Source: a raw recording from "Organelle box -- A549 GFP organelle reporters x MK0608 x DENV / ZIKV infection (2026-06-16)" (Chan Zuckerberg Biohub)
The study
Live A549 human lung adenocarcinoma cells carry one GFP organelle marker and one mCherry virus reporter. They are left uninfected or given dengue or Zika virus, with MK-0608 (an inhibitor of viral genome replication) or its solvent DMSO.

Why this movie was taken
It is one of 16 fields of well D2 (dengue virus plus 30 µM MK-0608), part of a collection comparing infection and drug arms; with this marker there are also dengue/DMSO and uninfected DMSO or MK-0608 wells. Top left: GFP-TOMM20, mitochondrial outer membrane (maximum projection, perhaps not the whole cell depth). Top right: label-free phase, one plane. Bottom left: mCherry pAL40, dengue infection sensor; from general knowledge, not the record, such sensors sit in the endoplasmic reticulum and move to the nucleus once cut by the viral protease. Bottom right: merge, GFP green, mCherry magenta. Spinning-disk confocal, 0.353 µm per pixel, gamma 0.7, fixed contrast; bright parts can saturate. Four frames at 0, 6, 12 and 18 h; filming began a few hours after virus addition, dose not given. Cells can move, divide or detach between frames; no bleaching, drift or focus correction.

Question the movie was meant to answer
Where is the sensor signal in each cell over 18 h with drug present, and do mitochondria or cell number and shape change?

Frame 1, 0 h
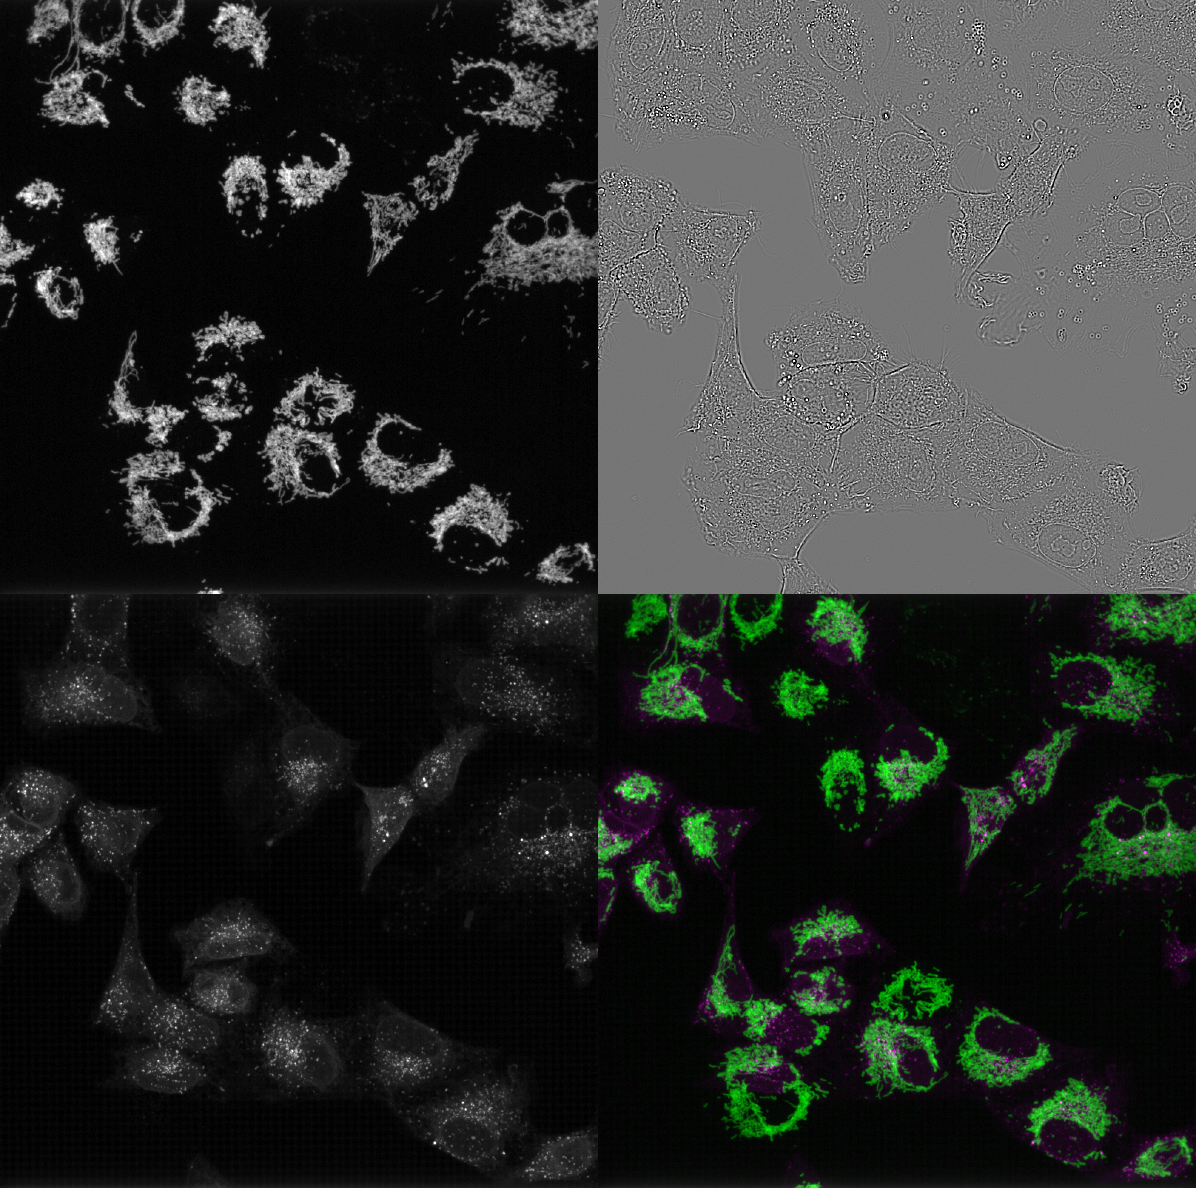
These A549 lung epithelial cells have met dengue virus with its polymerase blocked, and the question is whether any infection gets far enough to show. Dengue normally enters by endocytosis and translates its RNA genome at the ER. Its NS2B-NS3 protease cuts the viral polyprotein, and should also cut the sensor, releasing mCherry to the nucleus. MK-0608, a nucleoside analogue, should stop genome copying, leaving only incoming genomes to make protease. Mitochondria matter because other studies report that dengue alters their fusion and fission.

A few hours after virus addition, the sensor looks largely uncut: mCherry is faint across the cytoplasm and concentrated in juxtanuclear puncta, and no nucleus clearly outshines its cytoplasm. The puncta are probably sensor in lysosomes, where mCherry resists degradation, or aggregates. Several cells with strong TOMM20 carry little or no visible sensor, so they cannot report infection either way.

TOMM20 outlines dense mitochondrial networks of tubules and short rods, gathered around or to one side of the nuclei; one large cell wraps them around at least two nuclei, perhaps after failed cytokinesis. Phase shows spread, attached cells in subconfluent patches, without widespread rounding. Early infection would look the same, so this is only the baseline.

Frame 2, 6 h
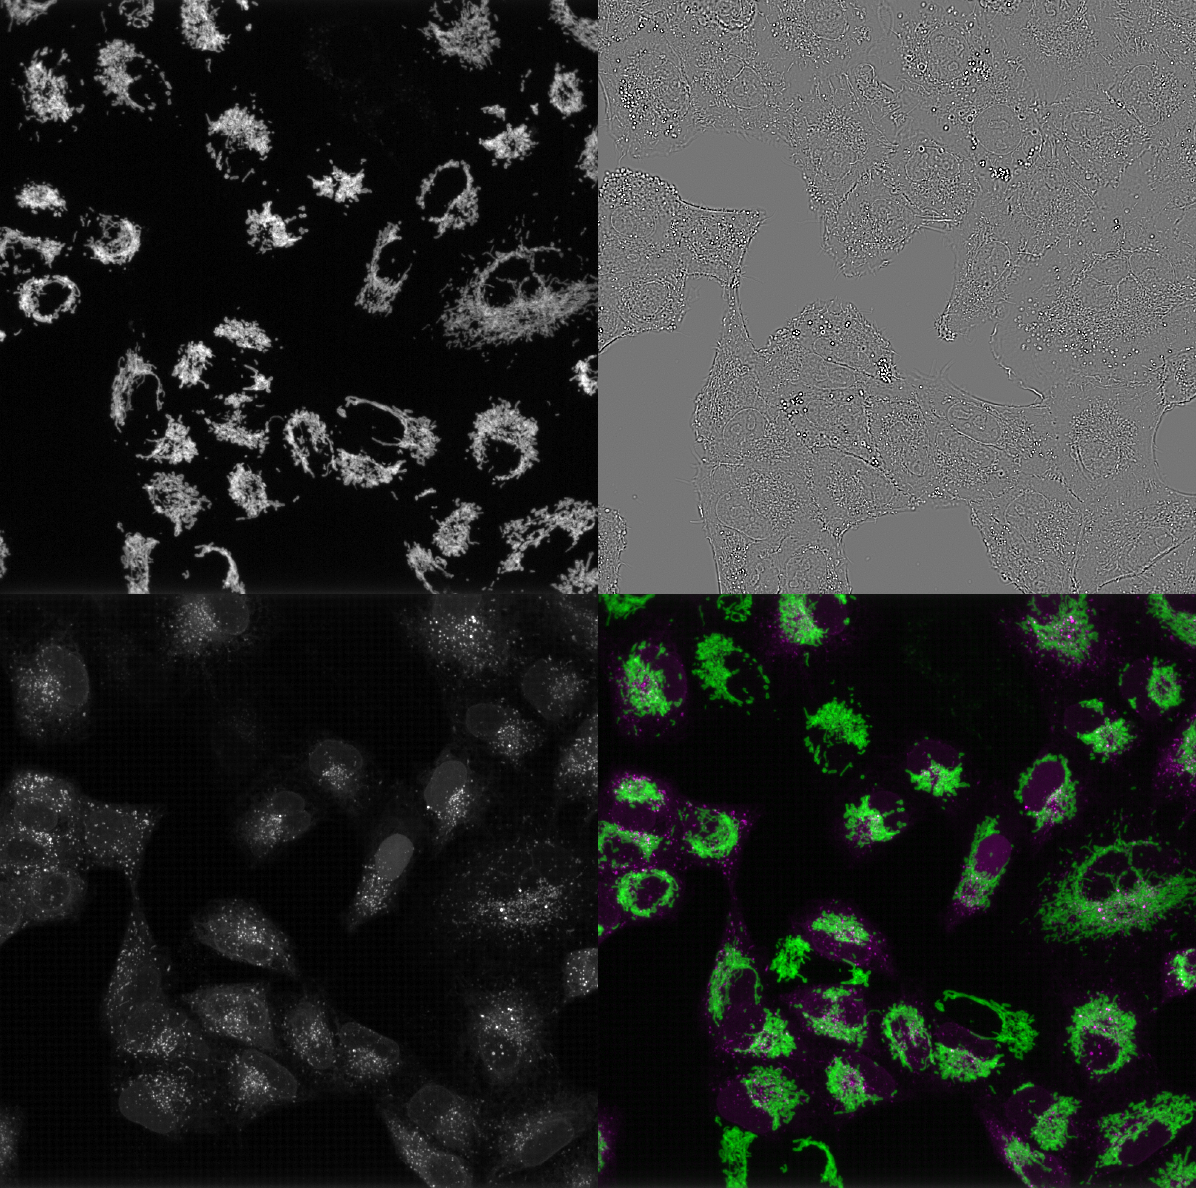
Dengue protease has probably begun cutting the sensor in two cells despite MK-0608. The two slender neighbours in the gap between patches, whose nuclei did not stand out at 0 h, now have mCherry filling the nucleus evenly, nearly three times the cytoplasm in one and about one and a half times in the other. Uninfected cells, with or without drug, show no such filled nuclei at this time, so spontaneous cleavage or leakage is an unlikely cause. Translation of incoming genomes could supply this protease without any copying, or the drug may block incompletely. In one dengue/DMSO field about ten of 23 sampled nuclei are already this clear, so the drug is probably slowing release. Several other cells here show faintly visible nuclei, too weak to call, and most keep cytoplasmic puncta.

The mitochondria stay networked, including in the two nuclear-positive cells, with no wholesale fragmentation. The large multinucleate cell shows a broader network mainly because more of it now lies within the field. The cells keep moving and fill more of the gaps; a close sensor-positive pair stands where one such cell was, perhaps after division, though six hours leaves lineage uncertain. Phase shows no widespread rounding or loss.

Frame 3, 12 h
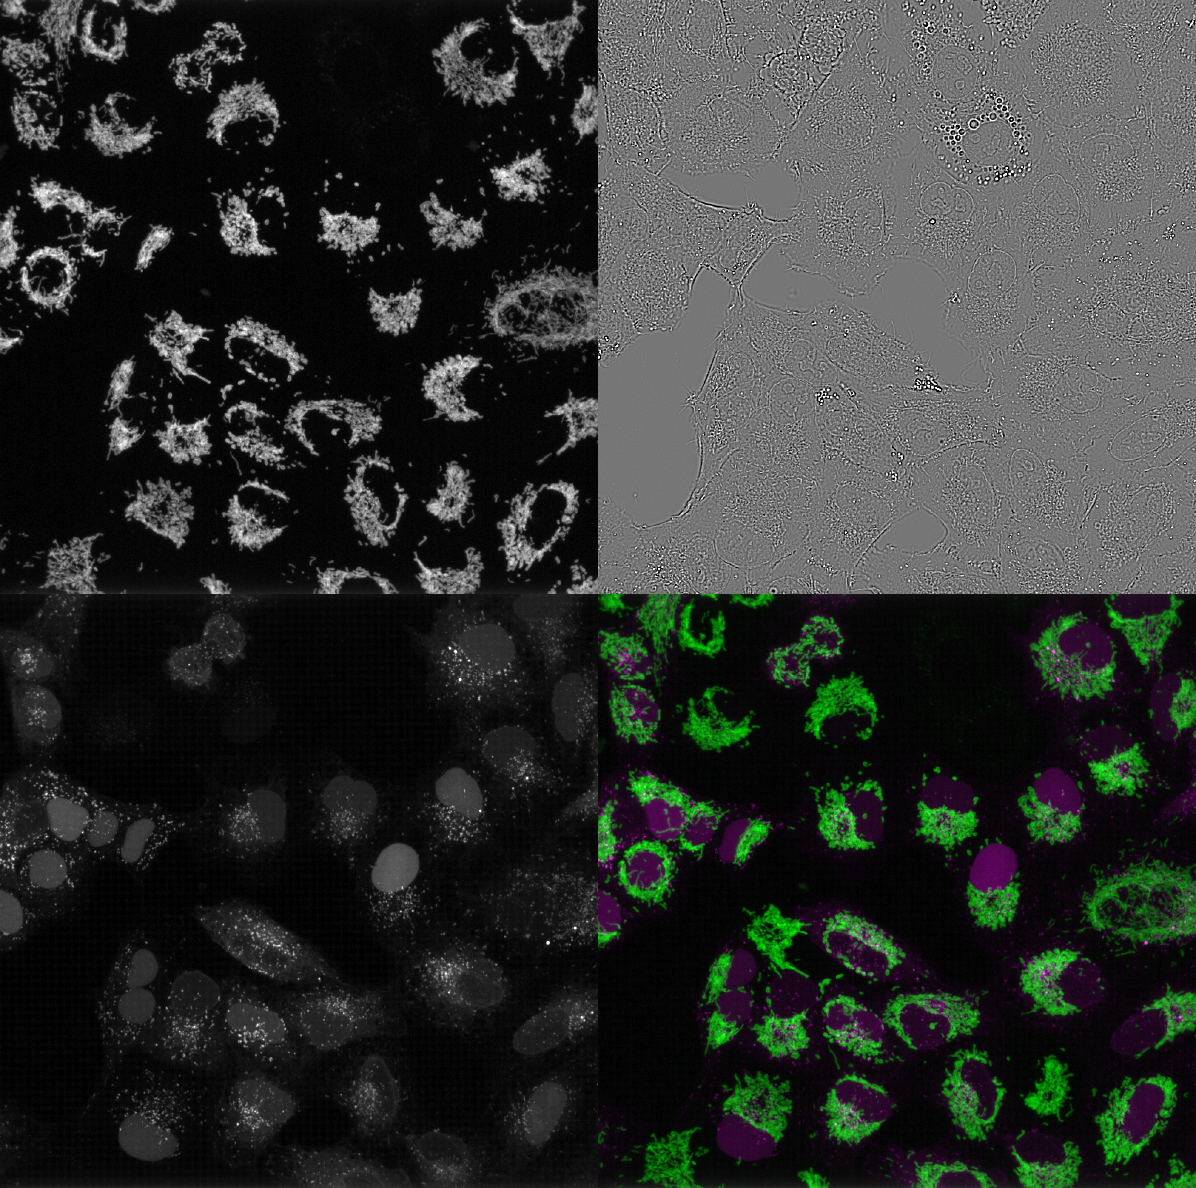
Sensor release has spread from two cells to about half of those that can be scored, with others borderline. Their nuclei now fill evenly with mCherry and outshine the surrounding cytoplasm, including the left-hand cluster, where few nuclei stood out at 6 h. The slender cell leading then is still the brightest, but most others are modest, and one elongated cell remains mainly cytoplasmic. Puncta persist, as they do in uninfected cells, so that pool is probably not readily cleaved. The uninfected wells, with and without MK-0608, still have no smoothly filled nuclei, so this broad rise needs infection and most likely reports viral protease. Whether that protease comes from incoming genomes alone or from leaky replication remains open.

Mitochondria are slightly shorter in some cells, with stubby rods and small rings, but uninfected networks vary as much between fields and times, so neither a viral nor a drug effect is supported. The large multinucleate cell keeps long tubules and no clear nuclear mCherry. Two rounded, touching cells near the vesicle-laden ones have ragged, separate mitochondria and are probably finishing division. Cells have otherwise spread to narrow the gaps, leaving about 5% of the field bare. Two neighbouring nuclei in nearly TOMM20-negative, sensor-negative cytoplasm, probably two cells, are now ringed by large vesicles, possibly vacuoles or lipid droplets.

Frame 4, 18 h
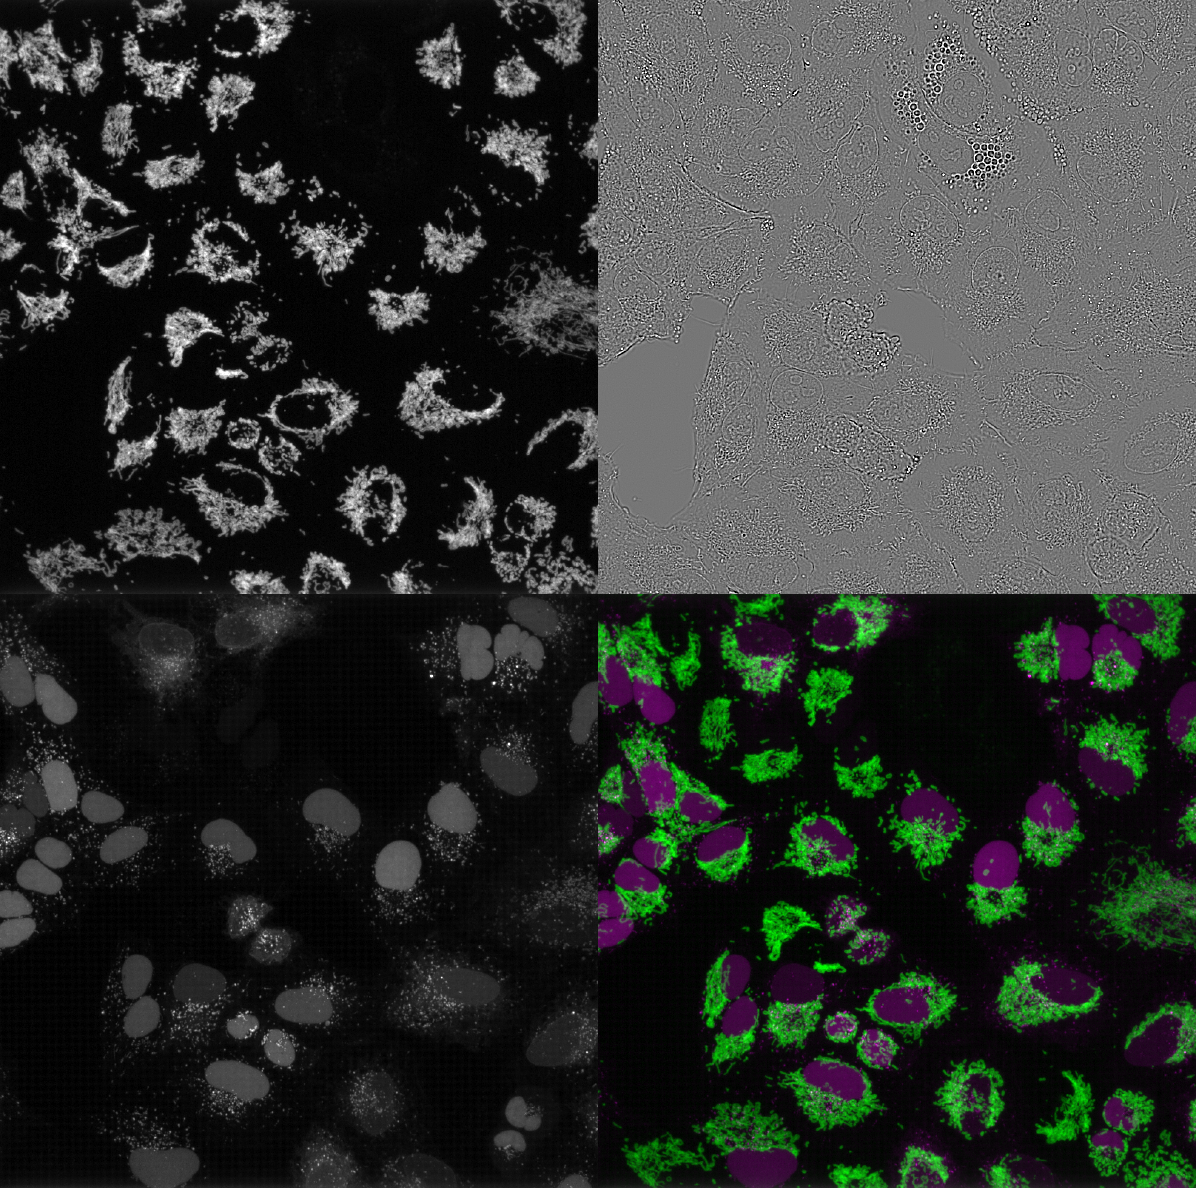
Sensor release has deepened: about 32 of 41 sampled nuclei are now smooth and well above a dimmer cytoplasm, where many were only modest at 12 h. Cleaved reporter probably keeps entering nuclei and staying there, so signal could accumulate even from low protease activity. Uninfected cells, with or without MK-0608, still show none of this, which makes basal cleavage a poor explanation. In one dengue/DMSO field the nuclei are about one and a half times brighter, so MK-0608 probably weakens and delays the protease signal without abolishing it. Protease from incoming genomes and incomplete block both still fit. Exceptions remain: the large multinucleate cell, a few spread cells at the edges and one compact pair have no clear nuclear excess.

The cells evidently keep dividing. Three close pairs of small, compact cells stand where single cells were, one replacing the elongated, mainly cytoplasmic cell, and are probably recent daughters. The other two pairs have filled nuclei and stand where nuclear-positive cells were, so sensor cleavage probably did not prevent division. Mitochondria are short pieces and rings in the newest pairs, as expected after mitotic fission. Elsewhere tubules and short rods persist, with no further shortening.

In the two nearly TOMM20-negative cells the vesicles have gathered into denser clusters without becoming clearly larger, probably stress or lipid storage. The population is nearly confluent, about 3% of the field staying bare, without evident widespread death.

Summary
Dengue enters A549 cells and translates its genome at the ER, where the viral protease processes the polyprotein and should cut the sensor, sending mCherry to the nucleus. MK-0608 should block genome copying but not this first translation. At 0 h the sensor was cytoplasmic and punctate, with no clearly nuclear-positive cell. By 6 h one slender cell had a bright nucleus and a neighbour a weaker one. By 12 h about half of the sampled nuclei stood clearly above their cytoplasm, and by 18 h about 32 of 41 did, with a few cells, including one compact pair, staying mainly cytoplasmic. Nuclear retention could let even slow cleavage accumulate. Mitochondria remained networks of tubules and rods; short pieces were clear mainly in compact, probably newly divided pairs. The population spread and apparently divided toward confluence, with bare area falling from about 22% to 3% of the field and no evident widespread death.

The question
Largely answered. The sensor sits in cytoplasm and puncta at 0 h, gives its first clear nuclear signal at 6 h, fills about half of scorable nuclei by 12 h and most by 18 h. Cells lacking visible sensor cannot be scored. Uninfected fields, with DMSO or MK-0608, keep the sensor cytoplasmic and punctate for 18 h, so the release needs virus and is not basal cleavage; a similar published sensor also stayed put in mock-infected cells and began moving about 8 h after dengue infection [PMC9640912]. One dengue/DMSO field released sensor earlier and to brighter nuclei, so MK-0608 probably slows and weakens protease activity without abolishing it, though cell density differs and each arm is one well. Incoming-genome protease and incomplete block both still fit; reported 50% inhibition of several flaviviruses, dengue included, needs 5-15 µM [PMC4862633], so 30 µM need not be complete. Mitochondria show no collapse, and their slight shortening lies within the range of uninfected fields, although dengue protease can cut mitofusins in A549 cells [PMC4696832]. Cells become more numerous and crowded, with some compact pairs, but no general rounding. Six-hour gaps prevent firm lineage, and migration also affects numbers.

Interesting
First, nuclear release is uneven. One slender cell leads from 6 h, while the multinucleate cell and a compact pair lack clear nuclear signal at 18 h. This could reflect differing virus uptake, protease, sensor level or dilution in a large cell. The difference is clear, the cause uncertain; stain for NS3 and double-stranded RNA, and compare an uncleavable sensor. Two compact pairs stand where nuclear-positive cells were, so cells with cleaved sensor probably still divide.

Second, two neighbouring, nearly TOMM20-negative and sensor-negative cells accumulate vesicles, scattered around their nuclei at 6 h and packed into clusters by 18 h. Lipid droplets, vacuoles or lamellar-body-like storage (A549 derive from alveolar epithelium) are possible. Accumulation is clear, identity unknown and virus involvement unsupported, since these cells cannot report infection; use lipid and lysosome dyes.

Third, at 18 h two adjacent mCherry-filled nuclei near the top right are lobed, standing where one large-nucleus cell was at 12 h, and the large multinucleate cell persists throughout. Lobed and multiple nuclei also occur in uninfected fields, so they are probably a feature of these A549 cells rather than of virus or drug; failed cytokinesis or abnormal mitosis is possible. Confidence is moderate. Film DNA and membranes every few minutes in all arms.

